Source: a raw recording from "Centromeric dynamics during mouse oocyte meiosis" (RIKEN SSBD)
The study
A collection of confocal time-lapses of live mouse oocytes in meiosis, on SUMO, PIAS ligases, Sgo2 and PP2A at centromeres, and on centromeric cohesion.

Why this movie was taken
It is one of several recordings of oocytes expressing mEGFP-PIAS1, a SUMO ligase fused to a green fluorescent protein; companion movies show the dominant-negative C350S form. This recording was not chosen for what it shows and may be uneventful. Left panel: fluorescence, a maximum projection of 10 planes 2.7 µm apart, with mEGFP-PIAS1 in green and H2B-mCherry (chromosomes) in magenta. Right panel: transmitted light, middle plane only. Each panel is about 30 µm wide (0.094 µm per pixel), so only part of the oocyte may be in view. There are 105 frames about 9.46 min apart, from 0 to 983.4 min; 9 are missing and black. The stage at the first frame is not recorded. Projection hides depth, so overlapping signals may lie in different planes. Images are smoothed (gamma 0.8), with one fixed contrast per channel for this movie; a weak channel can show mostly background. Bleaching is uncorrected. Jumps of the whole field are probably microscope re-centring.
Question the movie was meant to answer (inferred from the record): where is PIAS1 in the oocyte relative to the chromosomes, and does this change during meiosis?

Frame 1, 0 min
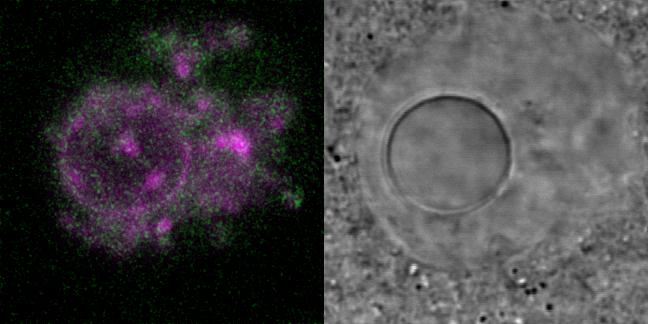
This is a fully grown mouse oocyte in prophase of meiosis I, its germinal vesicle (nucleus) intact. In transmitted light the nucleus is a smooth, pale region about 25 µm across, set in granular cytoplasm, and holds one large nucleolus about 11 µm wide. H2B-mCherry shows uncondensed chromatin forming a rim around the nucleolus and spreading beside it. This suggests the "surrounded nucleolus" configuration, which in other work goes with transcriptional silencing and readiness to mature. The brighter H2B clumps are probably chromocentres, where pericentromeric heterochromatin gathers; those that seem to lie inside the nucleolus may sit above or below it in the projection.

High cAMP normally holds prophase arrest, and one frame cannot show whether this oocyte has already been released from it. When cAMP falls, CDK1 activates, the envelope breaks down, bivalents condense and a spindle forms; homologues then separate at anaphase I, while Sgo2–PP2A protects centromeric cohesin so that sister chromatids stay paired until meiosis II. PIAS1 promotes SUMO attachment to proteins, so its location hints at where it could act in these steps.

For now mEGFP-PIAS1 is dim and grainy but clearly nuclear: it follows the chromatin, including the perinucleolar rim and patches at its edges, at several times the level of the surrounding cytoplasm, and is weaker over the nucleolus. SUMO itself is enriched along the heterochromatin rim in such oocytes (PMC9194678), so PIAS1 is where its product is known to gather. No distinct centromeric foci can be made out.

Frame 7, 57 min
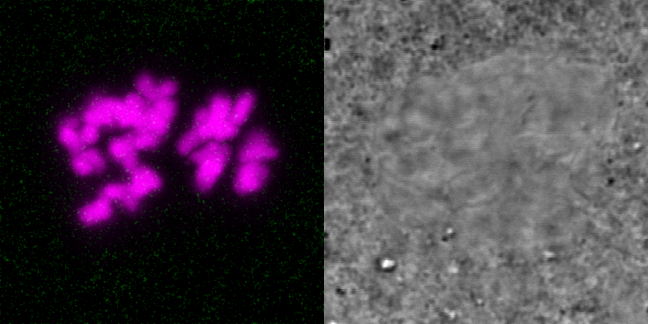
The oocyte has resumed meiosis and entered prometaphase I. Up to 19 min the nucleus and nucleolus persist while chromatin draws into threads. By 28 min the nuclear boundary is gone and the nucleolus has shrunk to a remnant a few micrometres wide, so germinal vesicle breakdown falls within one 9.5-min interval, a switch-like change expected of rising CDK1 activity. Breakdown this early means the oocyte was probably already released from arrest at 0 min.

The chromatin, freed from the nucleolar rim, forms thick strands at 28 min, then shortens and separates into compact bodies, probably bivalents, by 57 min. H2B-mCherry brightens mainly as histones are packed more densely, though new synthesis may add to it. A granule-poor zone still surrounds the chromosomes, where a spindle probably assembles.

mEGFP-PIAS1 over chromatin falls by nearly half between 9 and 19 min, while the nuclear outline is still visible, and is near background by 28 min. An early leak through the weakening envelope or release from chromatin could start the loss, and dilution into the much larger cytoplasm could complete it; degradation or bleaching could contribute. No centromeric foci are detectable.

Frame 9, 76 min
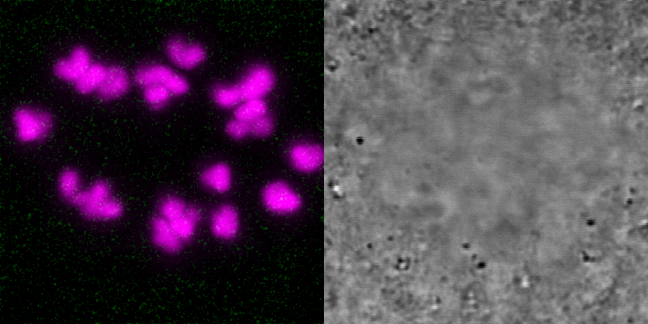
The bivalents have moved outward and now surround an almost chromosome-free centre. At 57 min they were crowded into two broad groups spanning about 20 µm; by 76 min they form a loose ring of compact single bodies and small clusters, about 28 µm across its long axis, with one bivalent lying further in.

In other mouse oocytes, microtubules nucleated from many acentriolar organising centres form a ball after breakdown, and bivalents are carried to its surface and then into a belt around the early spindle. That probably explains this spreading, though microtubules are unlabelled. A fully covered sphere should project some chromosomes over its middle, so the empty centre favours a belt seen nearly along its axis, unless the planes missed the top and bottom. The surrounding granule-poor zone has lost its sharp edge.

mEGFP-PIAS1 remains near background, with no enrichment distinguishable on chromosomes or in the central zone.

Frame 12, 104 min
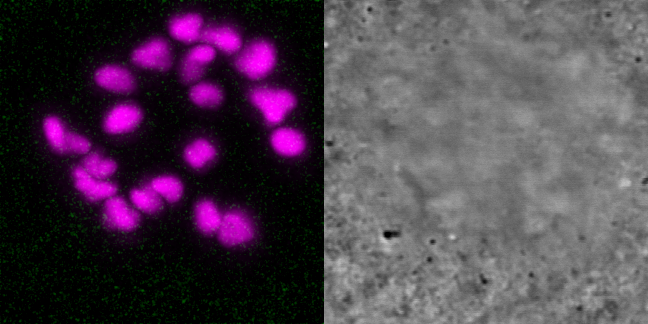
The bivalents have spread apart from one another along the ring, as expected while prometaphase I chromosomes are sorted over the early spindle. At 85 min most still sat in clusters of several; by 104 min they are mainly single or paired compact bodies. About 19 or 20 can be counted, close to the 20 bivalents expected in a mouse oocyte. Their arrangement has also become rounder and narrower, from about 28 to 24 µm across.

Microtubules and chromosome-arm motors probably slide and push the bivalents apart, before stable end-on kinetochore attachments form; in other mouse oocytes those attachments mature over hours. Three bodies now project well inside the ring, so an axial view of a clean belt is less certain than I suggested: a tilted belt or an incompletely covered spindle surface would also fit. No metaphase plate has formed.

mEGFP-PIAS1 stays near background, without detectable enrichment on chromosomes or at centromeres.

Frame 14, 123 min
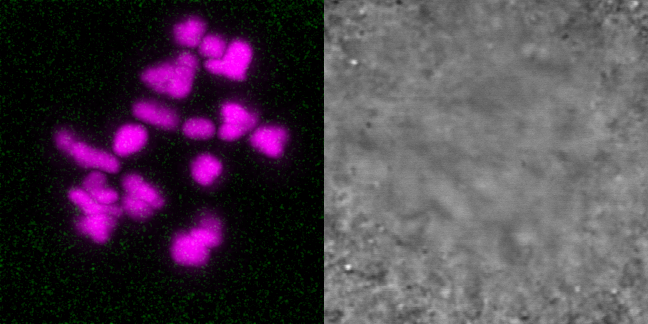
The bivalents are still being rearranged in prometaphase I, and the open ring has broken up. By 113 min several have gathered into clusters along one side, and by 123 min more are grouped. Others lie in a loose row across what had been the mostly empty centre. The whole set still spans about 22–23 µm, so the bivalents have changed neighbours without gathering into a plate.

Microtubules and motors probably carry the bivalents over the spindle surface while kinetochore attachments remain unstable. Rotation of the spindle could give a similar change in projection, and bodies that seem to touch may lie at different depths. The filled centre further weakens my axial-belt reading from 76 min. A few bodies look longer, which could mean bivalents under tension, but tilt or end-to-end overlap is equally possible.

mEGFP-PIAS1 remains a faint grain across the field, with no chromosomal or centromeric enrichment.

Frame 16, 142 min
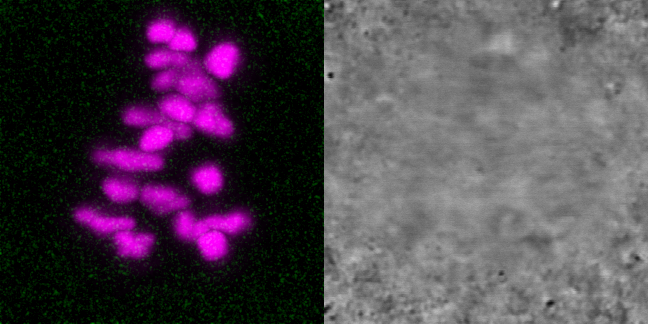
The bivalents are starting to align along a common axis, an early sign that the spindle is becoming bipolar in prometaphase I. By 132 min the set has narrowed from about 22 to 17 µm, while its long dimension stays near 22 µm, and by 142 min it forms a loose, uneven band. Many bivalents are now elongated roughly parallel to one another and across the band. One is about 6 µm long, unless it is two lying end to end.

Opposing poleward pulls on homologous kinetochores, resisted by chiasmata and arm cohesion, would stretch bivalents this way, so the tension I offered at 123 min as one possibility is now better supported. The spindle axis probably runs across the band, although rotation of the spindle toward a side view could also narrow the projection. Several rounded bodies still lie away from the band's middle, so congression is incomplete and there is no tight metaphase plate.

mEGFP-PIAS1 is still faint, but its grain has been thickening evenly across the oocyte since about 104 min. This probably reports newly made fusion protein building up in the cytoplasm; there are no centromeric foci.

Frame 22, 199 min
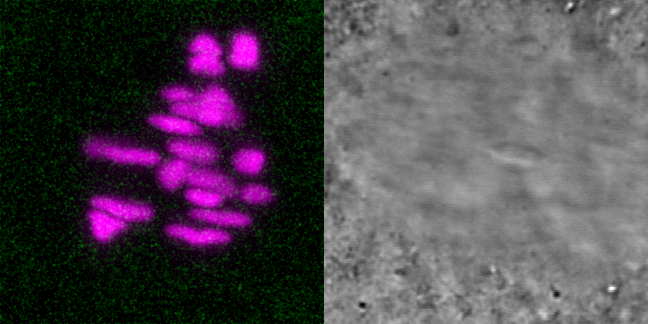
The spindle now looks more clearly bipolar: most bivalents have turned to lie nearly parallel, stretched across the long axis of the set, although congression is still incomplete. The parallel order was uneven at 142 min and is clear by 170–180 min. At 199 min a central stack of slender bodies lies with similar tilt, flanked by a stretched bivalent about 7 µm long. That persistent shape fits sustained pulling on homologous kinetochores, with chiasmata and arm cohesion holding the homologues together.

The set has not tightened into a plate; it remains about 17–18 µm wide. One compact bivalent drifts outward by 189 min and lies closer again at 199 min, and neighbours keep changing. Such moves probably reflect unbalanced or corrected kinetochore attachments, though tilt and spindle rotation also shift the projection. Rounded bodies may be less stretched or seen end-on. This is still prometaphase I, with no homologue separation.

Diffuse mEGFP-PIAS1 has roughly doubled since 142 min and fills the oocyte evenly, so the fusion protein is accumulating without gathering into centromeric foci.

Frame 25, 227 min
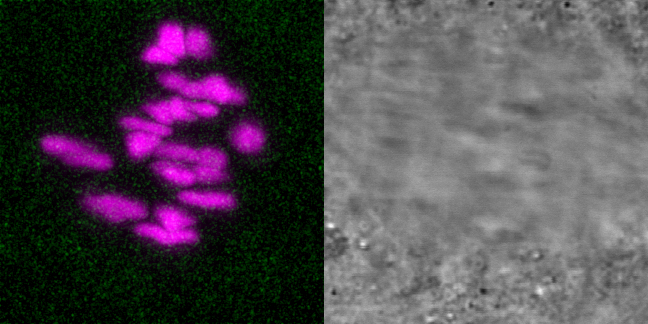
Prometaphase I congression continues one bivalent at a time, with gains and losses. A compact bivalent that sat on one flank beside an elongated one at 199 min moves steadily inward over three intervals, about 8 µm relative to the central stack, and joins its end by 227 min. Over the same period the stretched, 7-µm-long bivalent on that flank drifts about 2–3 µm outward, so the set widens from about 18 to 21 µm instead of tightening.

The outlier keeps its length and tilt, so it is probably still pulled from both ends but unevenly; stretching alone does not place a bivalent at the equator. The rounded body on the opposite flank stays apart, either poorly stretched or seen end-on. The granule-poor zone extends along the bivalents' shared axis with faint streaks, which fits a spindle lying that way, though spindle rotation could contribute to the shifts.

mEGFP-PIAS1 still shows no enrichment at chromosomes.

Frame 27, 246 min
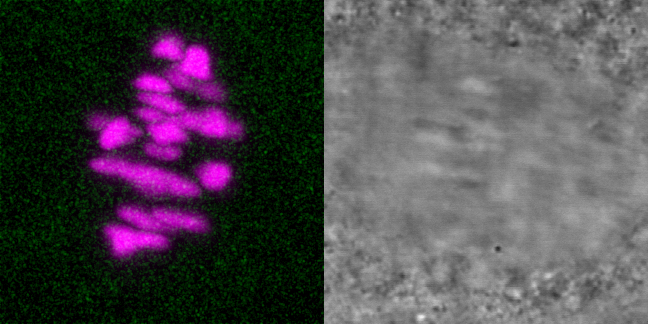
Both flanking bivalents have been drawn back toward the middle of the set, so congression has outpaced drift over this interval. The set narrows from about 21 to 15 µm, its tightest so far, while its length stays near 21 µm. Most of the narrowing comes after 236 min. The rounded body on one flank then moves inward by about 3 µm, and the outlying elongated bivalent on the other flank merges in projection with the stack. The resulting body is about 10 µm long, probably two or more bivalents overlapping end to end rather than one overstretched bivalent.

The outlier's return probably reflects a corrected or better-balanced kinetochore attachment, or chromosome-arm motors pushing it toward the equator. A compact body has meanwhile edged about 2 µm outward, so the gains remain uneven. Bivalents keep their shared tilt, still stretched across the band. This remains late-aligning prometaphase I, without a tight plate or homologue separation.

mEGFP-PIAS1 shows no centromeric enrichment above the grain.

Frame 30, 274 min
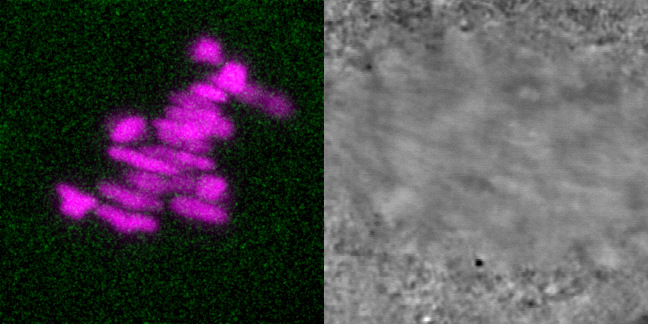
Congression has lost ground in prometaphase I: several bivalents have been drawn toward opposite spindle sides, so the set widens from about 15 to 22 µm. A dim, elongated bivalent slides out from beside a compact neighbour and stands clear of the set by 265 min. By 274 min the neighbour has shifted toward it, closing the gap. At the other end of the set, a compact body lags toward the opposite side, turning the band oblique.

The bivalents largely keep their shared tilt, so simple in-plane spindle rotation is unlikely; uneven poleward pulls and unstable attachments probably contribute, although out-of-plane turning remains possible. The 10-µm body has now resolved into slender bivalents lying side by side, supporting the overlap proposed at 246 min. Streaks along their axis still fit a bipolar spindle. Homologues have not visibly separated.

mEGFP-PIAS1 shows no detectable chromosomal or centromeric enrichment.

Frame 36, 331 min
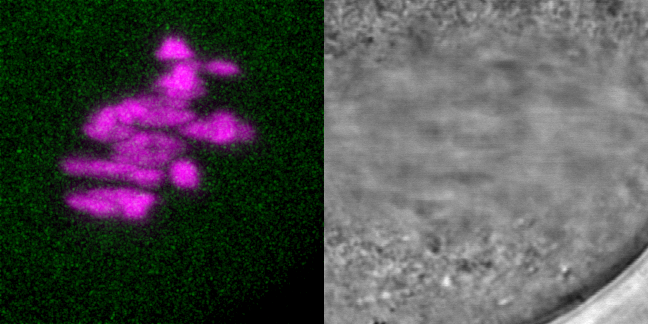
The oocyte is still in prometaphase I: its bivalents shuttle along a bipolar spindle, and each gain in alignment is offset by a new outlier. The compact body and the dim elongated bivalent that lagged on opposite flanks at 274 min rejoin the set by 284–293 min. A slender, 7-µm bivalent then slides poleward out of the stack, and another stands out on the opposite side. The slender one draws partly back after 312 min, while the other remains out, so the set is still about 18 µm wide. Unstable or unbalanced kinetochore attachments probably drive this turnover.

The bivalents and the fibrous streaks have turned together by 10–15°, so the spindle itself probably rotated slightly. More of the oocyte's edge is in view, but field drift prevents a claim of spindle migration.

mEGFP-PIAS1 now fills the oocyte and stops at its edge, so the grain is a cellular signal. It has risen steadily, more than fourfold since 142 min in this display, which fits accumulating fusion protein better than fixed autofluorescence. Over the bivalents it is only about a fifth brighter than nearby, too little to exclude bleed-through from H2B-mCherry, and there are no foci.

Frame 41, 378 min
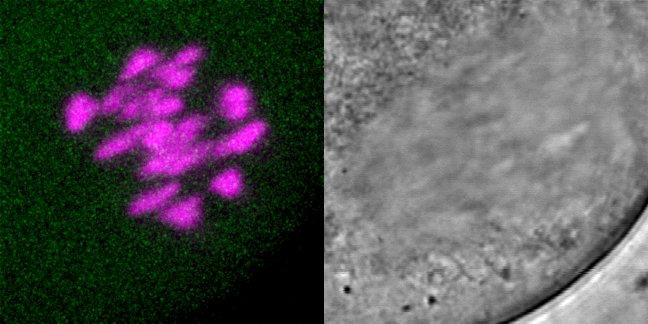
The spindle has turned as a unit in prometaphase I, while several bivalents remain away from its middle. From 340 to 378 min the elongated bivalents swing together from nearly flat to about 25–30° tilt, and the fibrous streaks and granule-poor zone turn the same way. The spindle axis now runs more nearly parallel to the nearby cortex. Forces from cytoplasmic actin could turn it, but this nearly round oocyte rolling as a whole would look similar.

Individual bivalents are now better separated. The dim outlier rejoins the set by 359 min, but a rounded bivalent emerges on the same flank at 340 min and stays out, and a compact body separates toward the opposite pole by 378 min. Neither stretches along the spindle axis as its neighbours do, so these probably lack balanced bipolar attachment. The set widens to about 20 µm, then returns to about 17 µm. No homologue separation is visible.

mEGFP-PIAS1 is still mostly diffuse, but it averages about 25% more over the bivalents than beside them. That excess has roughly doubled since 274 min while H2B-mCherry brightness has not changed, so weak recruitment to chromosomes is likely. No centromeric foci are resolved.

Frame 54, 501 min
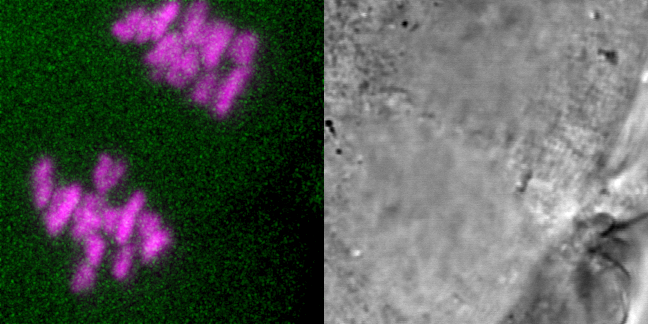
The oocyte has completed congression and entered anaphase I, with homologues separating within about 19 min after hours of slow alignment. From 397 to 435 min the lagging bivalents join the set, which tightens into a stretched metaphase I plate, about 10 µm deep along the spindle at 444–454 min and 12–14 µm deep by 473–482 min. Chromosomes and fibres also turn a further 40–50° until the spindle runs roughly along the nearby cortex. Several rounded bivalents stay compact while aligned at the plate's ends, so their shape alone was weaker evidence for unbalanced attachment than I suggested at 378 min.

The plate is intact at 482 min; by 501 min two sets lie about 17 µm apart. APC/C activation and separase cleavage of arm cohesin probably released the homologues, while Sgo2–PP2A would keep sister centromeres joined; the rod-like bodies are probably dyads. The disturbed cortex level with the midzone may be furrowing, but the field also shifted.

mEGFP-PIAS1 gathers on the chromosomes as the plate forms. From 378 to 482 min its level there rises from about 1.25 to 1.5 times that of the nearby cytoplasm, and both separating sets keep it at 501 min. The excess triples while H2B-mCherry brightens by only about a sixth, so bleed-through cannot explain it. The coating is broad, with no clear centromeric foci and no signal yet between the sets.

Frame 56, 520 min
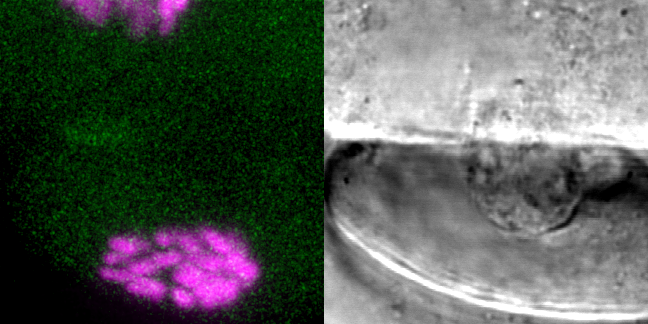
The oocyte is in late anaphase to telophase of meiosis I and appears to be extruding the first polar body. Between 501 and 511 min the facing edges of the homologue sets move to about 16 µm apart, then more slowly to 18 µm by 520 min, as the spindle elongates. A thin line, about 10 µm long, crosses the granule-poor spindle halfway between them at 511 min, probably overlapping midzone microtubules.

The spindle axis has swung toward the surface, by spindle rotation or rolling of the oocyte. By 520 min one set sits in a smooth dome under the zona, with a sharp boundary level with the midzone. This supports furrowing, but one transmitted plane cannot show complete closure, and the 10-µm granular body there may be a fragment. The dyads in the dome have packed into a flatter oval and turned sideways.

mEGFP-PIAS1 still coats both homologue sets broadly, well above the nearby cytoplasm, so recruitment that began on the plate continues after the homologues part. By 520 min it also appears away from the chromosomes for the first time: a faint 6-µm streak at midzone level, off the axis between the sets. Midzone enrichment is possible, but one frame cannot exclude autofluorescence. No centromeric foci appear.

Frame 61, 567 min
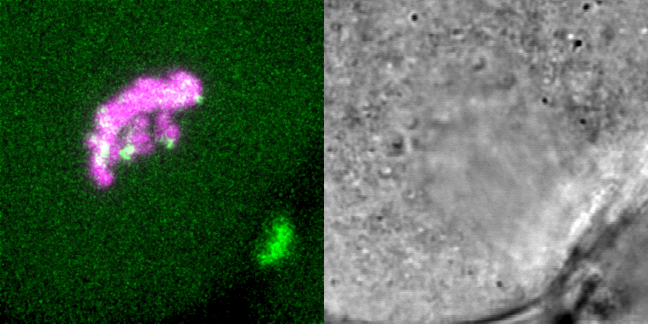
The oocyte has completed homologue separation and is moving toward meiosis II, while mEGFP-PIAS1 builds up strongly at the division site and on the chromosomes together. The oocyte's set packs into a smooth mass by 539 min, then curves into an arc, and individual bodies, probably dyads, come away from its midbody-facing side by 567 min. With no nucleus visible, this probably reflects passage into prometaphase II without interphase, as CDK1 activity rises again. The polar-body set has left the field.

The faint PIAS1 streak brightens more than threefold by 530 min, lying across the spindle axis at the oocyte–polar body boundary, then shortens from about 6 to 5 µm and thickens, brightest at 548–558 min. Its persistence there makes the autofluorescence I considered less likely and supports recruitment to the narrowing midzone, probably a forming midbody.

The coating of PIAS1 on the oocyte's chromosomes climbs in parallel, to about 2.4 times the nearby cytoplasm by 558 min. Chromosome packing adds to this, but PIAS1 keeps rising to 567 min as the mass loosens. Grains show within the coating at 558 min and become distinct foci by 567 min, some at the tips of separated bodies. Such tips could be centromeric in mouse telocentric chromosomes, but without a centromere marker telomeric ends are equally possible.

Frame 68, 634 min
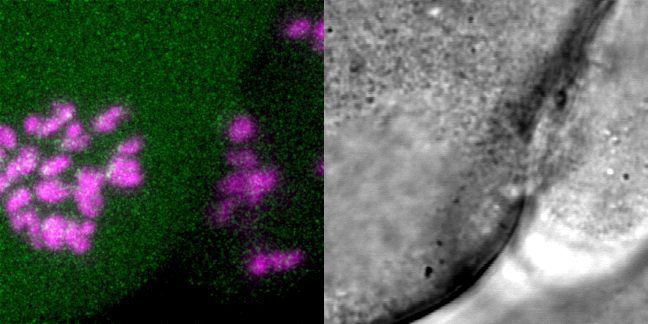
The oocyte has entered prometaphase II, and the bright PIAS1 foci on its chromosomes prove transient. By 577 min the compact arc resolves into individual bodies, and PIAS1 foci multiply on and between them, most prominently at 577–596 min. At 586 min one V-shaped body, probably a dyad with splayed sister arms, carries PIAS1 at its apex. That favours a centromere-near position for at least this focus over the telomeric alternative I left open at 567 min, though foci elsewhere remain unassigned.

The foci weaken from 605 min, and by 634 min only small grains remain as the dyads spread over the granule-poor spindle region. PIAS1 does not leave the chromosomes: their excess over the cytoplasm falls by about half, to some 1.6 times the nearby level. The diffuse signal stays constant meanwhile, so bleaching is unlikely; part of the PIAS1 probably dissociates as the new spindle forms. Its midbody-like patch, already fading by 577 min, is barely detectable by 634 min, perhaps as the midbody is remodelled.

The polar body now has its own outline and much less diffuse PIAS1 in projection than the oocyte. Its chromosomes are condensed and scattered, with only a weak PIAS1 coating and no clear foci. No metaphase II plate is visible yet.

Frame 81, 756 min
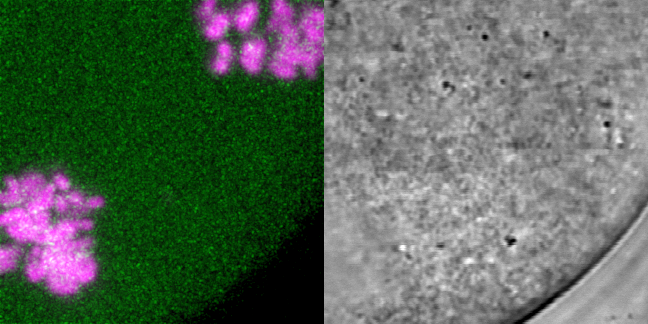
The oocyte progresses through prometaphase II as its spindle organises the dyads, while the boundary with its polar body drops out of view. The loosely spread bodies draw closer by 652 min, then lie as slender, roughly parallel rods about 4–5 µm long by 671 min. This order persists through 738 min, as expected if sister kinetochores are pulled toward opposite poles while protected centromeric cohesin holds the sisters together; Sgo2–PP2A protection is inferred here. By 756 min the rods look more crowded, probably because the spindle or oocyte has turned. Part of the set is cut off by the field edge, so a stable plate cannot be confirmed.

The cleft between oocyte and polar body is still visible at 662 min, but by 681 min granular cytoplasm fills the space beside it and the outline is smooth. A second chromosome set, probably the polar body's, enters from 681 min. By 690 min its surroundings are nearly as bright in diffuse PIAS1 as the oocyte, whereas the polar body had been much dimmer, and by 756 min its short bodies form rough rows. The furrow may have regressed and returned this set to the oocyte; a polar body rolled over or under the oocyte would look similar in projection.

mEGFP-PIAS1 leaves faint grains around 652 min, then an even coating on the dyads at about 1.6 times the nearby cytoplasm. It forms no distinct centromeric foci while the dyads are under probable tension.

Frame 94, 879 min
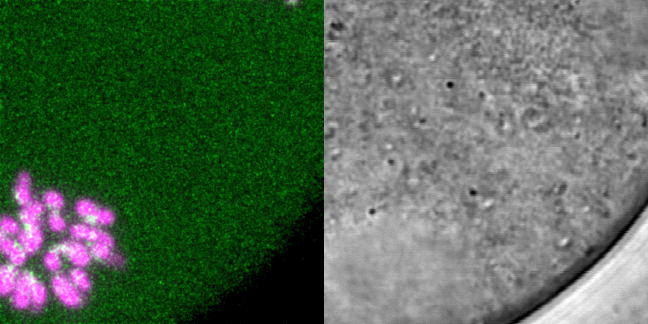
The oocyte's dyads remain paired in meiosis II, and mEGFP-PIAS1 gathers into foci on them again. Parallel rods are clear again at 775–794 min, so the crowding at 756 min was probably a turned view. By 860 min this order loosens, and by 879 min the dyads form a loose rosette of separate bodies, many two-lobed and pointing in varied directions. The spindle has probably turned toward an end-on view, although some loss of alignment is possible; the lobes staying paired argues against anaphase II.

The second chromosome set also lines up as parallel, two-lobed rods at 766 min before drifting mostly out of view. Such order suggests that a spindle pulls on these chromosomes too, which fits their return to the oocyte's cytoplasm better than an isolated, degenerating polar body.

The even PIAS1 coating on the dyads strengthens from about 785 min, and distinct foci emerge by 842 min and sharpen by 860–879 min. One lies partway along a rod at 860 min, and several lie at the waist between lobes at 879 min. If each lobe is a sister chromatid, this favours the joined centromeric region over distal telomeres, though no centromere marker confirms it. Total PIAS1 over the chromosomes rises while the diffuse level hardly changes, so this is probably real recruitment, although reorientation may make foci easier to see.

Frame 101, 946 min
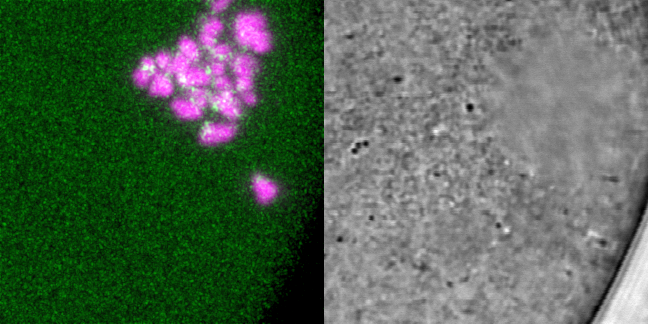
Two condensed chromosome sets now appear to share this oocyte's cytoplasm, and mEGFP-PIAS1 marks both. The set followed through meiosis II keeps its two-lobed bodies and foci at least to 908 min, then leaves as the field shifts. The second set enters from the opposite corner by 898 min and by 946 min lies beside a granule-poor zone, probably a spindle region, continuous with granular cytoplasm and inside the same outer edge. This strengthens the case that the polar body was resorbed or never fully cut off, although one transmitted plane cannot exclude a boundary elsewhere.

The second set forms a loose cluster without a plate. Its PIAS1 foci lie between lobes and on some ends, and the coating on its chromosomes has become as strong as on the first set, so both probably respond to the same cytoplasmic state. A lone body, 2–3 µm across, sits about 7 µm away with a PIAS1 spot at the end facing its set, where a centromere being pulled inward would lie. It is probably an unaligned dyad, though a single chromatid is possible. A body also stands apart at the edge of the first set at 927–936 min, but most of that set is then out of view. Neither set shows clear anaphase II.

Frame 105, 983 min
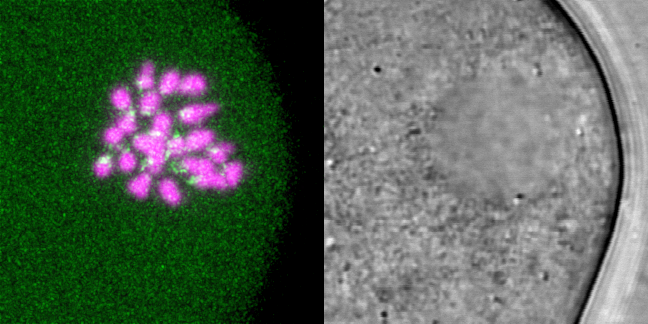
The lone chromosome returns to its set, so the meiosis II spindle is still gathering dyads, although no stable metaphase II plate forms. Its centre lies about 7 µm from its nearest neighbour at 946 min and about 3.5 µm away at 974 min, and by 983 min it can no longer be told apart from the set. Microtubule capture or arm-directed motors probably drew it in. Roughly 20 bodies are then countable despite overlap, which fits one set of dyads better than scattered single chromatids.

At 964–974 min many bodies lie parallel, as under bipolar pulling, but by 983 min they form a rosette about 14 µm across. The spindle probably turned toward an end-on view, though some loss of alignment is possible. Neither anaphase II nor a second polar body is visible here; the other chromosome set is out of view.

mEGFP-PIAS1 foci persist between bodies and at some ends, several facing the rosette's centre. They are probably near centromeres, but still unproven without a centromere marker.

